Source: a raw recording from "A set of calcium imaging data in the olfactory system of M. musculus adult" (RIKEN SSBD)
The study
A collection of two-photon GCaMP recordings in living adult mice, from olfactory sensory neurons (cell bodies in the epithelium, axon terminals in the bulb) and from mitral/tufted cell dendrites in olfactory bulb glomeruli. Nasal airflow is controlled; series vary airflow rate, odor, odor dilution, and periodic versus continuous flow. Each movie is one trial.

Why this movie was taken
It is trial 3 of field anterior4 at airflow rate 200 (probably mL/min), in the nasal airflow series. It images mitral/tufted cell dendrites in glomeruli; the GCaMP variant and mouse line are not given. Both panels show the same 509 x 509 µm field (1.99 µm per pixel). Left, gray: fluorescence, fixed contrast, lightly smoothed. Right: dF/F against the 0-9 s mean, blurred by 4 µm: black no change, red +30%, yellow +80%, white +150% or more (clipped), blue -25%, cyan -50%. There are 104 frames, 0.429 s apart, 0.0 to 44.2 s of a 45 s recording, with a 3-frame running mean. Stimulus times are not recorded; onset near 13 s is inferred from other sampled trials, and the offset is not given. Motion and bleaching are not corrected. The scan cannot resolve sniffs, so fast flicker or banding may be aliasing.

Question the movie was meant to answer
Does fluorescence in this field change around the airflow stimulus, and if so where, when and in which direction?

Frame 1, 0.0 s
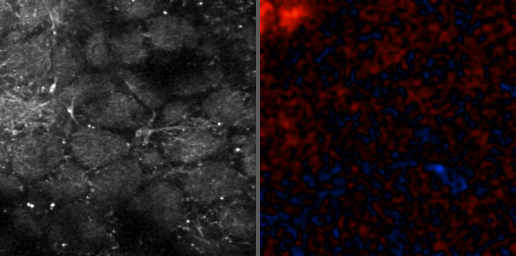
The field is the glomerular layer of the olfactory bulb, where mitral and tufted cells receive their input. GCaMP in their dendrites outlines rounded glomeruli, roughly 60 to 120 µm across, filled with fine tufts. A few brighter processes run between glomeruli and branch into them, probably primary dendrites or superficial tufted cells. The dark gaps probably hold unlabelled periglomerular cells and blood vessels.

In the mouse, sensory neurons expressing the same odorant receptor converge on one or a few glomeruli per bulb side and release glutamate onto these tufts, while local interneurons inhibit them. Depolarised tufts admit calcium, which brightens GCaMP; suppression of ongoing activity can dim it. Other work shows that many sensory neurons also respond to mechanical force, so airflow alone may drive some glomeruli and, through inhibition, quiet others. This trial tests that.

The field is now in its pre-stimulus state. Most glomeruli sit near their own 9 s mean with only grainy noise, including those in the close-up. The tufts in one corner glomerular region stand moderately above theirs, probably from spontaneous or breathing-linked activity, although drift or motion could contribute. A small patch at the edge of one lower glomerulus is slightly below its mean. Neither can be a response to airflow starting near 13 s.

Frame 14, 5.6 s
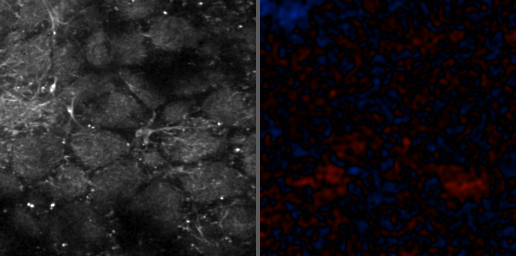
The mitral/tufted tufts are fluctuating spontaneously, glomerulus by glomerulus, well before the inferred airflow onset. In the lower glomerulus that first showed only a dim edge patch, GCaMP dips about 5-7% across much of the tuft for about three seconds, returns to its mean by about 4 s, and stands about 5% above it now. A glomerulus on the opposite lower side also moves from below to above its mean, but its dip is shorter, ending by about 2 s. The corner region does the reverse: its early excess fades within the first second or so, and it is now about 5% below its mean.

These changes fill individual glomeruli and differ between them, which favours local calcium changes over bleaching or whole-field motion. Tufts within a glomerulus share sensory input and are coupled, so they can rise and fall together; slow shifts in receptor-neuron drive or local inhibition probably contribute, and aliased breathing rhythm may too. Any airflow response must exceed this weak baseline wandering.

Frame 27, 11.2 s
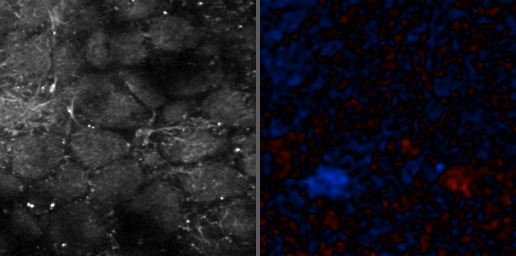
The mitral/tufted tufts are still wandering on their own, and one glomerulus is drifting toward lower calcium before the inferred airflow onset. It is the opposite lower glomerulus, the one whose early dip was shorter. Its GCaMP stays modestly above its mean until 7.3 s, when the excess extends into adjacent glomeruli, is below by 8.2 s and keeps dimming to 11.2 s, when it is about 10% down, with the loss centred on that one glomerulus. Its tufts probably lost excitatory drive or came under stronger local inhibition.

The lower glomerulus that began with the dim edge patch does the reverse: it stays above its mean throughout, strongest near 9.4 s and then weakening. Because the two diverge, one shared breathing alias or whole-field motion is an unlikely full explanation. A small glomerular patch at the upper border brightens from 8.2 to 9.9 s, peaking near 25% at 9.0 s, and the corner region dips, recovers, then dips weakly again. A glomerulus already low when air arrives could make later recovery look like a response.

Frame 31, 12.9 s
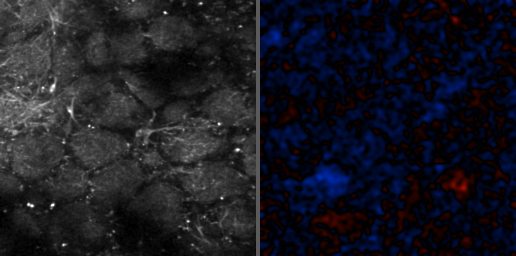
The mitral/tufted tufts show no clear airflow response yet and reach the inferred onset with their local imbalance intact. In the dimmed lower glomerulus, GCaMP recovers to about 6% below its mean by 12.4 s but is about 9% below again at 12.9 s. That makes almost five seconds, more than twice as long as its first dip, so excitatory drive has probably stayed low or inhibition has persisted. The opposite lower glomerulus remains slightly above its mean, with the excess now concentrated in a smaller part of its tuft.

The other lower tufts stay within a few per cent of their means. Many upper and middle glomeruli now sit about 2-4% below theirs. This shallow, diffuse loss could be a shared fall in tonic input, but bleaching or slight focus drift would look similar. Any airflow effect should therefore be judged against these levels just before onset, not only the 0-9 s mean.

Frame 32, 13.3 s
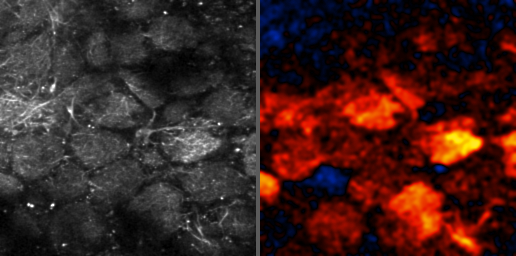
Many mitral/tufted tufts take on calcium together, close to the inferred airflow onset, far beyond the earlier wandering. The rise is graded by glomerulus: GCaMP reaches about 65-80% above its mean in the glomerulus entered by a branched process, and roughly 40-60% in one beside it, one below and two at the field edges. The upper glomeruli rise by less than 10%, and the upper corner stays slightly low; if each scan starts at the top, those tufts may only have been sampled before the input arrived.

Airflow probably drives sensory neurons through mechanical force, residual odour or altered breathing, and their glutamate depolarises the tufts; different receptor inputs could set the grading among tufts at the same scan level. Several interglomerular processes brighten too, suggesting calcium entry in parent dendrites. Stable landmarks and sharp glomerular borders argue against motion alone. The three-scan average understates the rise and blurs its start, which may lie up to one scan later.

The dimmed glomerulus stays below its mean over a smaller area, so inhibition may be offsetting its drive. Its opposite counterpart rises only slightly, to about 9% above its mean, so a head start did not bring a strong response.

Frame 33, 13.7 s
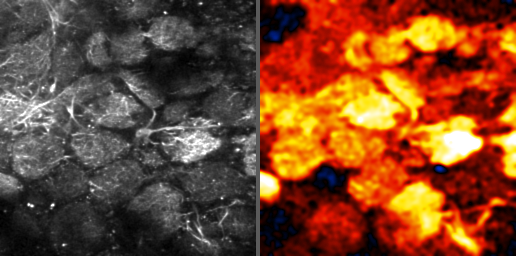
The mitral/tufted response nearly quadruples across the field within one frame step and now includes glomeruli that had barely joined. In the leading glomerulus, GCaMP reaches the +150% clip, so its peak is hidden, while its neighbour passes about 110%. An upper row of three glomeruli climbs from under 10% to about 60-85%.

This needs no spreading input. The lowest strong tufts only double, as a three-scan average would when the second responding scan enters it, mid-field tufts roughly triple, and the upper row starts from almost nothing. That order follows the scan from top to bottom, so sensory drive probably reached most tufts within one scan and caught it part-way down. Such broad recruitment is plausible: airflow drove sensory axons in about half of glomeruli, and mitral dendrites in about 80%, in other work (reviewed in PMC13116878).

Grading persists among tufts sampled together: some lower glomeruli reach only about 25-30%, and one below the leader stays near 15%. The dimmed glomerulus returns to its mean beside active neighbours, which fits weak input or lateral inhibition. Modest gains between glomeruli may include out-of-focus dendritic signal.

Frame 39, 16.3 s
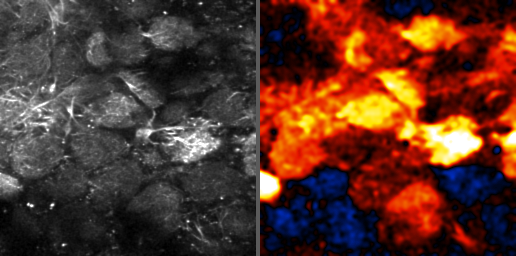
The mitral/tufted response peaks near 14.6 s and then separates into sustained, transient and suppressed glomeruli. At the peak many tufts pass the +150% clip, and their unclipped fluorescence puts several near 200%. By 16.3 s the leader and one edge glomerulus are still near or above the clip, the leader's neighbour holds about 80-90%, and two middle glomeruli have fallen to about 10-15%. Because this decay differs between glomeruli, GCaMP kinetics alone cannot explain it; adapting receptor input and growing inhibition probably contribute, though airflow may also have changed.

Several lower glomeruli reverse sign: one that had risen about 25% nears its mean by 15.0 s and sits below it from 15.4 s, and the weak one below the leader also drops. Their suppression follows glomerular outlines while neighbours remain active, which bleaching would not do. Lateral inhibition could cause it, but so could loss of tonic glutamate: during odour, suppressed mitral/tufted calcium was nearly always matched by reduced glutamate input in other work (PMC8059884).

The swelling where the leader's process branches, probably a tufted-cell soma, brightens slightly after the tufts scanned with it. By 16.3 s it has lost half its peak, sooner than the leader, so the cell's calcium does not simply follow the tuft.

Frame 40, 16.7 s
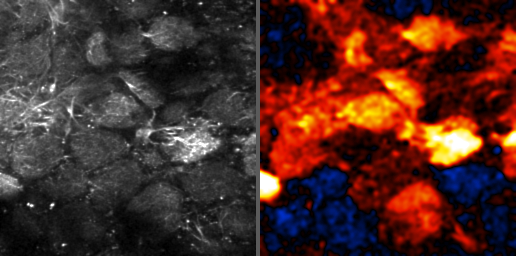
The active mitral/tufted tufts lose calcium together over this single scan step, while the suppressed glomeruli stay suppressed. In the leader's neighbour, GCaMP slips from about 80-90% to roughly 60-70% above its mean across the whole tuft. The upper glomeruli and the broad glomerulus toward the opposite edge lose a similar or slightly different share. The leader weakens around its margin and, in unclipped fluorescence, falls by about a tenth overall. The probable soma at its branch point falls faster, by about a third, so the parent cell is losing calcium ahead of its tuft.

A shared fall suggests that common sensory drive is easing, through receptor adaptation or breathing phase, with GCaMP's decay and the three-scan average smoothing it. One lower glomerulus holds near 35-40%, which makes a uniform field-wide dimming less likely. The suppressed lower glomeruli neither deepen clearly nor recover, so inhibition or reduced tonic drive probably persists. Weak patches now fall just below the mean in the upper corner and in the middle glomerulus that had already faded, but these remain close to baseline noise.

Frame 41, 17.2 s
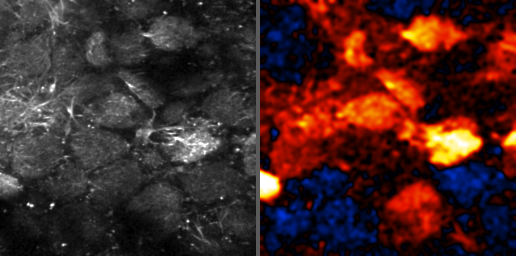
The mitral/tufted tufts keep losing calcium for a second scan step, and the decline now shows in the leading glomerulus too. GCaMP in the leader's neighbour slips from about 65% to roughly 50% above its mean. The leader's clipped core shrinks and breaks up, and its probable tufted-cell soma dims further, to about a third above its mean. The lower glomerulus that had held near 35-40% also eases, while one edge glomerulus stays clipped.

Losing about a quarter of the excess per step looks more like sensory drive waning through adaptation than ending abruptly, though slow GCaMP decay and the running mean could hide a sharper stop. The upper glomeruli fall little or not at all, so drive or inhibition probably still differs between inputs.

The suppressed glomeruli barely change as their neighbours weaken. If lateral inhibition holds them down, it has not yet relaxed measurably; reduced tonic drive would fit as well. The upper corner falls below its mean over a wider area, but still within its earlier wandering.

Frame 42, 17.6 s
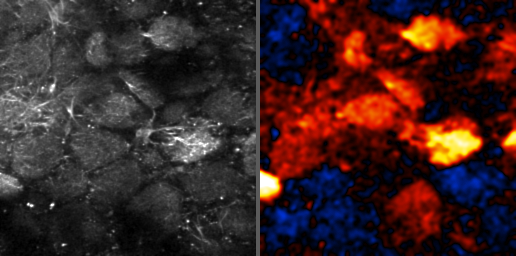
The mitral/tufted tufts go on losing calcium for a third scan step, and suppression now reaches slightly further between glomeruli. GCaMP in the leader's neighbour eases to about 40% above its mean, about half its 16.3 s level, while the lower active glomerulus falls to about 20%. The leader keeps only scraps of its clipped core, and its probable tufted-cell soma dims with it.

A slow GCaMP variant could smooth a decay after input stops, but it does not set this pace: the middle glomeruli had already lost about half their excess per step before 16.3 s, and the neighbour now loses under a quarter. The upper glomeruli barely fall, so some receptor inputs probably persist while others adapt.

The suppressed lower tufts fill in toward the active lower glomerulus, and small patches of the faded middle glomeruli dip below their means. Inhibition may be outlasting excitation here, though reduced tonic drive or less out-of-focus signal from active dendrites could also contribute.

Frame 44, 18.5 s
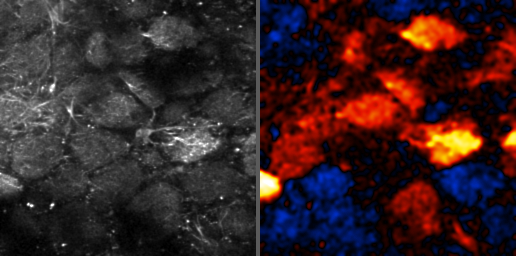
The mitral/tufted tufts are now losing calcium unevenly: the decay slows in the leader's neighbour but carries on in the upper glomeruli. GCaMP in the neighbour slips only slightly, from about 40% to 36% above its mean, while the small upper glomerulus loses about a third of its excess and the larger one beside it also weakens. The upper glomeruli decline later than the neighbour did, and the neighbour's levelling off is now the better hint that some sensory drive persists, although a slow indicator tail could look similar over two scans.

The leader falls below the clip almost throughout and dims toward its branch point, whereas one edge glomerulus keeps a clipped core.

The suppressed lower glomeruli become more evenly low across their tufts instead of recovering as excitation wanes, the previously dimmed one reaching about 12% below its mean. Inhibition probably persists, or their tonic drive stays reduced; less stray signal from active dendrites may also reveal more of the deficit.

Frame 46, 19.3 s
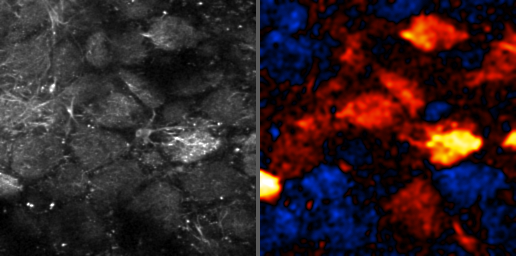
The mitral/tufted population is separating further: the strongest tufts hold their calcium while several weaker responders keep losing theirs. The leader stops declining, with GCaMP staying around 80-100% above its mean and its core slightly brighter at 19.3 s, and one edge glomerulus stays near the clip. A simple indicator tail would keep falling, so these inputs are probably still driven, although breathing phase or self-sustained dendritic activity could also help.

The large upper glomerulus and the small one beside it continue down, the latter to about 15-20%. The broad glomerulus toward the opposite edge fades to roughly 10%, whereas the active lower one holds near 15%. The leader's neighbour slips a little more, to about 30%, so its levelling off was only a slowing.

The small round glomerulus above the leader, which had gained about 60-70% at the peak, is now about 9% below its mean beside that still active tuft. Inhibition may be outlasting its excitation, though lower tonic input fits too. One faded middle glomerulus begins a similar, weaker dip. The suppressed lower glomeruli show no recovery, and the upper-corner deficit widens; drift could contribute to that broader loss.

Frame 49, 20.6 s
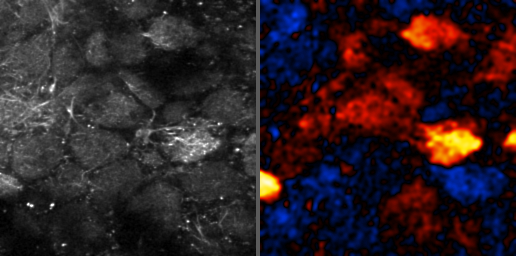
The moderately driven mitral/tufted tufts keep losing calcium, and even the leader begins to give some up by 20.6 s. GCaMP in the leader's neighbour eases from about 30% to 20% above its mean, the elongated glomerulus beside it fades similarly, and the lower active glomerulus dims slightly. The leader holds near 90% until 20.2 s, then drops to about 75%, while both upper glomeruli change little, so some inputs are probably still driven. The edge glomerulus slips at its core. The leader's probable tufted-cell soma keeps sinking, to under 10%, although its tuft remains strongly raised; its calcium may depend on more than local tuft input.

The faded middle glomerulus and tufts below it sit weakly under their means over a wider area, consistent with lingering inhibition, reduced tonic drive or slow drift. Some suppressed lower glomeruli become a few per cent less negative, but changes this small are within their earlier wandering, and the one below the leader stays low. Suppression therefore cannot yet be said to be ending.

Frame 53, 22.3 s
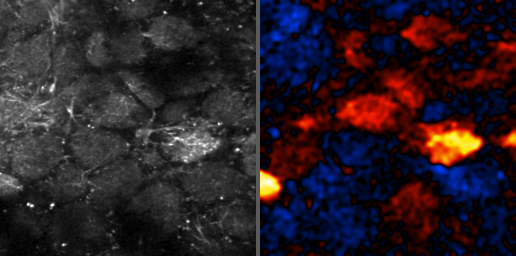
The mitral/tufted responses are now moving in opposite directions: the leader's neighbour regains a little calcium while the large upper glomerulus loses it. GCaMP in the neighbour climbs gradually from about 20% to 26% above its mean, with a clearer glomerular outline. The upper glomerulus declines from about 34% to 13%. A passive indicator tail cannot rise, so the neighbour probably receives renewed sensory drive or loses some inhibition; a slow breathing alias could also contribute.

The leader loses about a fifth of its excess by 21.0 s and regains it by 22.3 s, so its excitation is sustained but fluctuating. The small active glomerulus at the field edge nearest it shrinks and dims, while the one at the opposite edge stays near 100%.

The suppressed glomerulus below the leader stays about 10% low, and a compact bright structure at its border, perhaps a small cell body or entering process, has dimmed to about 20% below its mean since 21.0 s. The faded middle glomerulus deepens slightly as a tuft-shaped deficit, favouring local inhibition or reduced tonic input over uniform drift.

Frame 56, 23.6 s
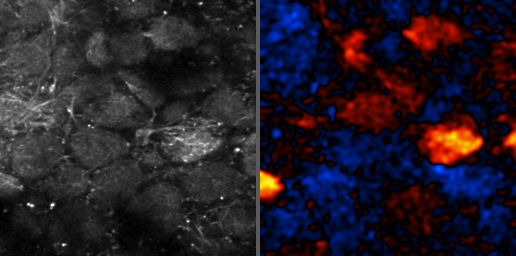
The mitral/tufted tufts begin to lose calcium together at 23.6 s, after one more set of opposing swings. Until 23.2 s the small upper glomerulus brightens, from about 12% to 22% above its mean, and the large one recovers slightly, while the leader's neighbour gives up its small gain. These swings probably reflect shifting receptor input or inhibition, although an aliased breathing rhythm could also produce them.

The last step is different. GCaMP falls by about a quarter in both the leader and the strong edge glomerulus, the neighbour drops from about 20% to 13%, and the elongated glomerulus beside it fades too. The two upper glomeruli do not fall yet, but if each scan starts at the top they were sampled earlier, so a loss of shared sensory drive could already have begun. A further fall in them would support that.

The lower active glomerulus nears baseline. Suppression persists in the faded middle glomerulus and in the one below the leader, and barely changes while nearby excitation falls, so the two are not tightly coupled at this timescale.

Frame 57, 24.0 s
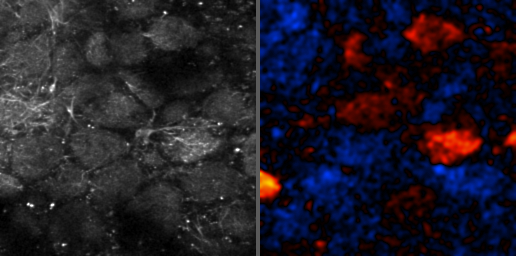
The mitral/tufted tufts that had kept their calcium longest now lose it together with the weaker responders. In the leader, GCaMP drops across the whole tuft within one scan step, from about 55% to 30% above its mean, and the strong edge glomerulus slips from about 65% to 50%. Both upper glomeruli now dim too, so the small one's recent rise was brief, while the elongated glomerulus beside the leader's neighbour fades almost to baseline.

Because even the sustained tufts in separate rows fall, and those scanned first follow a step later, a common drop in sensory drive is likelier than separate local adjustments. Airflow may have just stopped, the fall beginning about 10 s after the first rise, but a breathing phase or alias could look the same over two steps. Only continued decay would favour an ending.

The suppressed glomerulus below the leader and the faded middle one stay low, with no rebound. Inhibition or reduced tonic input therefore probably outlasts this loss of excitation, although drift could add to the broader deficit.

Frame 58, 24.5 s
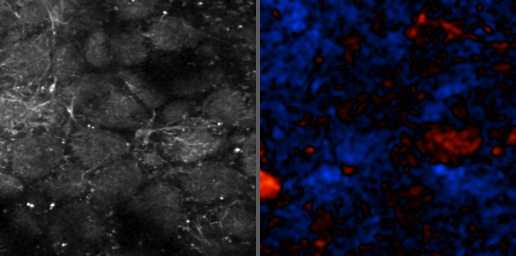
The mitral/tufted tufts keep losing calcium, and fast, so the drop at 24.0 s now looks like the end of the main excitatory drive. GCaMP in the leader falls to about a third of its last value, near 10-15% above its mean. The leader's neighbour breaks up into near-baseline patches, and the small upper glomerulus almost vanishes. The large upper glomerulus empties at its centre but keeps some excess at its margins, perhaps in thicker entering processes, though slight motion could add to such a rim. Only the strong edge glomerulus stays clearly elevated, near 30%.

Airflow has probably stopped, though a breathing pause could look the same. Because GCaMP can fall this quickly, a slow indicator is a less likely reason for the gentler decline at 16.7-17.6 s, which favours fading drive then.

Suppression is ending in some glomeruli but not others. The two lowest suppressed ones have just climbed back to about their means, whereas the one below the leader and the previously dimmed one stay about 10% low. Weak deficits also extend between the upper glomeruli. Local inhibition or tonic input probably differs between these tufts, with drift or lost out-of-focus signal possibly contributing.

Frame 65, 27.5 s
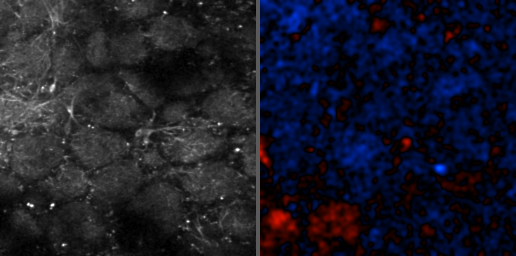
The mitral/tufted tufts swap roles as the main response ends: the driven glomeruli empty, and two that had been suppressed gain calcium. The leader reaches baseline by about 25.3 s, and the strong edge glomerulus follows by 26.6 s. Meanwhile the two dim lowest glomeruli, both 6-10% below their means during the response, cross them near 24.5-24.9 s. The one at the edge rises quickly to almost 20% by 26.2 s and holds; the larger climbs more slowly, to about 12% by 27.5 s. A sign reversal timed to the loss of drive looks like an OFF response, probably from release of lateral inhibition or rebound from it, though returning tonic sensory input could do the same. Stable landmarks argue against motion.

A small tuft beside the leader's probable soma and one interglomerular process brighten only briefly, fading by about 26.6 s.

The suppressed glomerulus below the leader jumps to slightly above its mean at 25.3 s, and the lower dimmed one returns near baseline more gradually. Suppression tied to the stimulus therefore seems to lift. The faded middle glomerulus stays low, only slightly more than the upper glomeruli, so bleaching or drift could explain both.

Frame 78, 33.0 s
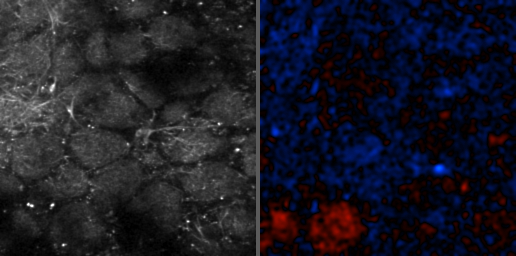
The two lower glomeruli that gained calcium after the main response keep most of it, while most of the field stays near its mean. GCaMP in the larger one climbs to about 15% above its mean by 28.7 s and holds there, and the smaller one at the edge eases from almost 20% to about 14%. The strongly driven tufts emptied within about two seconds, so an excess lasting over six seconds implies continuing calcium entry. Sustained release from inhibition or renewed sensory input therefore fits better than a brief rebound. Slow spontaneous wandering is possible, and their dim baseline magnifies the fractional change.

A small structure about 20 µm from the leader's probable tufted-cell soma, perhaps another cell or process, keeps a flickering excess near 20% until about 31 s and then loses it. The soma itself stays slightly below its mean, so that cell is not still active. The slight rise in the glomerulus below the leader fades to scattered patches.

The shallow upper deficit partly lifts from about 31 s, which bleaching alone cannot explain; recovering tonic drive or slow drift could. The faded middle glomerulus stays about 6-7% low, which reduced input or drift could explain.

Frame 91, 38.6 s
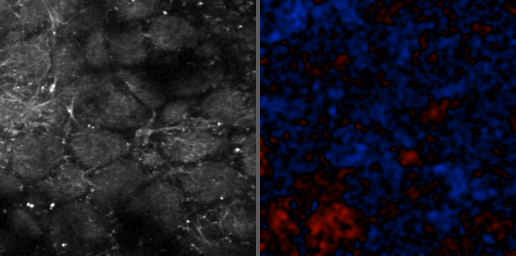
The mitral/tufted tufts are back to small, glomerulus-by-glomerulus fluctuations, with no second field-wide response. The small tuft beside the leader's probable soma, which flickered on after the main response, gains calcium again from about 36.0 s. It peaks near 30% above its mean at 36.9 s and falls to about 15% by 38.6 s, while the leader stays near baseline. This local event is probably a brief burst of receptor input or intrinsic dendritic activity, so its earlier flicker need not have been an OFF response.

The larger of the two elevated lower glomeruli eases slightly and becomes patchier by 36.0 s, but both remain about 6-12% above their means; tufts just above it rise weakly. Continuing input or reduced inhibition probably sustains them, though slow wandering remains possible.

The glomerulus below the leader dips weakly again after 36.9 s, so small deficits there can arise without strong neighbouring excitation. The small round glomerulus above the leader starts to rise at about 38.2 s. The shallow upper deficit returns by 34.8-36.9 s, making its lift near 31 s a fluctuation rather than recovery; the faded middle glomerulus stays low.

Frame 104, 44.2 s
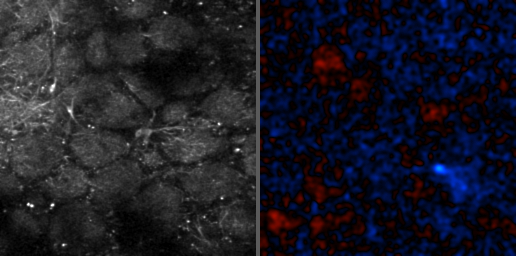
The mitral/tufted tufts end the recording fluctuating locally, with no second field-wide response. In the glomerulus below the leader, GCaMP stays about 5-8% low. The loss is deepest, about 25-35%, in the compact bright structure at its border, which has been dim since about 21 s and darkens only a little more now. It may be a small cell body or process losing tonic input or being inhibited, though slight focus drift could dim such a small structure more than the tuft.

The small tuft by the leader's soma fades by 39.5 s, which fits a brief burst. The small round glomerulus above the leader peaks near 18% at about 39.0-39.5 s, loses it and partly regains it by 44.2 s. A dim upper glomerulus climbs unevenly to about 13%.

The larger elevated lower glomerulus holds until about 41.6 s, then fades to patches. An excess lasting about 15 s and ending without a visible field-wide change could be prolonged disinhibition, slowly returning tonic input or wandering. The same two glomeruli rise after the response and fade again in another trial of this field, which favours a stimulus-linked change over chance wandering. The upper-corner deficit also lifts, so bleaching alone did not cause it.

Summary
Each glomerulus gathers axons of sensory neurons sharing one receptor type. Their glutamate excites mitral/tufted tufts, and local interneurons inhibit them; GCaMP reports the resulting calcium. Until 12.9 s, tufts wandered weakly, each glomerulus on its own. From 13.3 s many gained calcium together. Tufts scanned earlier in each frame appeared to lag, so the input probably reached most of them within a single scan, near 13.7 s. At 14.6 s the strongest passed +150%, several near 200%. Responses then diverged. The leader and the strong edge glomerulus declined slowly and stayed high, two middle glomeruli faded by 16.3 s, and several lower ones fell about 10% below their means. Drive or inhibition kept shifting, with small opposing swings between 20.6 and 23.2 s. From 23.6 s the remaining excited tufts lost calcium together, reaching baseline by about 26.6 s, which probably marks the end of the shared drive. The two lowest suppressed glomeruli then rose above their means, to about 15-20%, and the larger stayed raised until about 41.6 s. Otherwise the field returned to local fluctuations until 44.2 s, without a second shared response.

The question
Partly answered. Fluorescence clearly changes near the inferred onset: it first rises across most glomeruli (13.3-14.6 s), strongest in the leader, its neighbour, the large upper and the edge glomeruli. By 16.3-18.5 s the response is mixed, with sustained gains, fading gains and deficits in several lower glomeruli. The shared fall begins about 10 s after the shared rise, suggesting a stimulus of about 10 s. Glomerular borders and a field stable to within 1 µm favour calcium over motion. Another trial of the same field repeats the onset, the grading, most of the deficits, the fall at 23.6 s and the late gains, so these are not chance wandering. What the movie cannot show is that airflow was the cause: stimulus times are unrecorded, no trial without flow was compared, and residual odour or altered breathing could act too. Clipping hides the largest peaks in dF/F, and baseline wandering and slow drift make the weakest deficits uncertain.

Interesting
1. Some lower glomeruli reverse sign. One rose about 25% at 13.7 s and was below its mean from 15.4 s. Lateral inhibition could overtake weak excitation, but during odour, suppressed mitral/tufted calcium was nearly always matched by reduced glutamate input (PMC8059884), so lost tonic drive is as likely. The reversal is fairly certain, its cause is not. Test: image glutamate and tuft calcium together, and repeat trials while blocking GABA receptors.

2. Response durations differ: middle glomeruli faded within about 3 s, while the leader lasted about 10 s. Receptor types may adapt differently to airflow, or inhibition may shape the output. Confidence in the difference is high, in the mechanism low. Test: image sensory terminals and tufts together across flow rates, with breathing recorded.

3. The two lowest glomeruli, suppressed during the response, gained 15-20% as it ended. This looks like release or rebound, and it repeats in the other trial, but about 15 s of persistence is long for either. Confidence in the link to the stimulus is moderate, in the mechanism low. Test: vary stimulus duration, include no-flow trials, and see whether the rise follows offset.

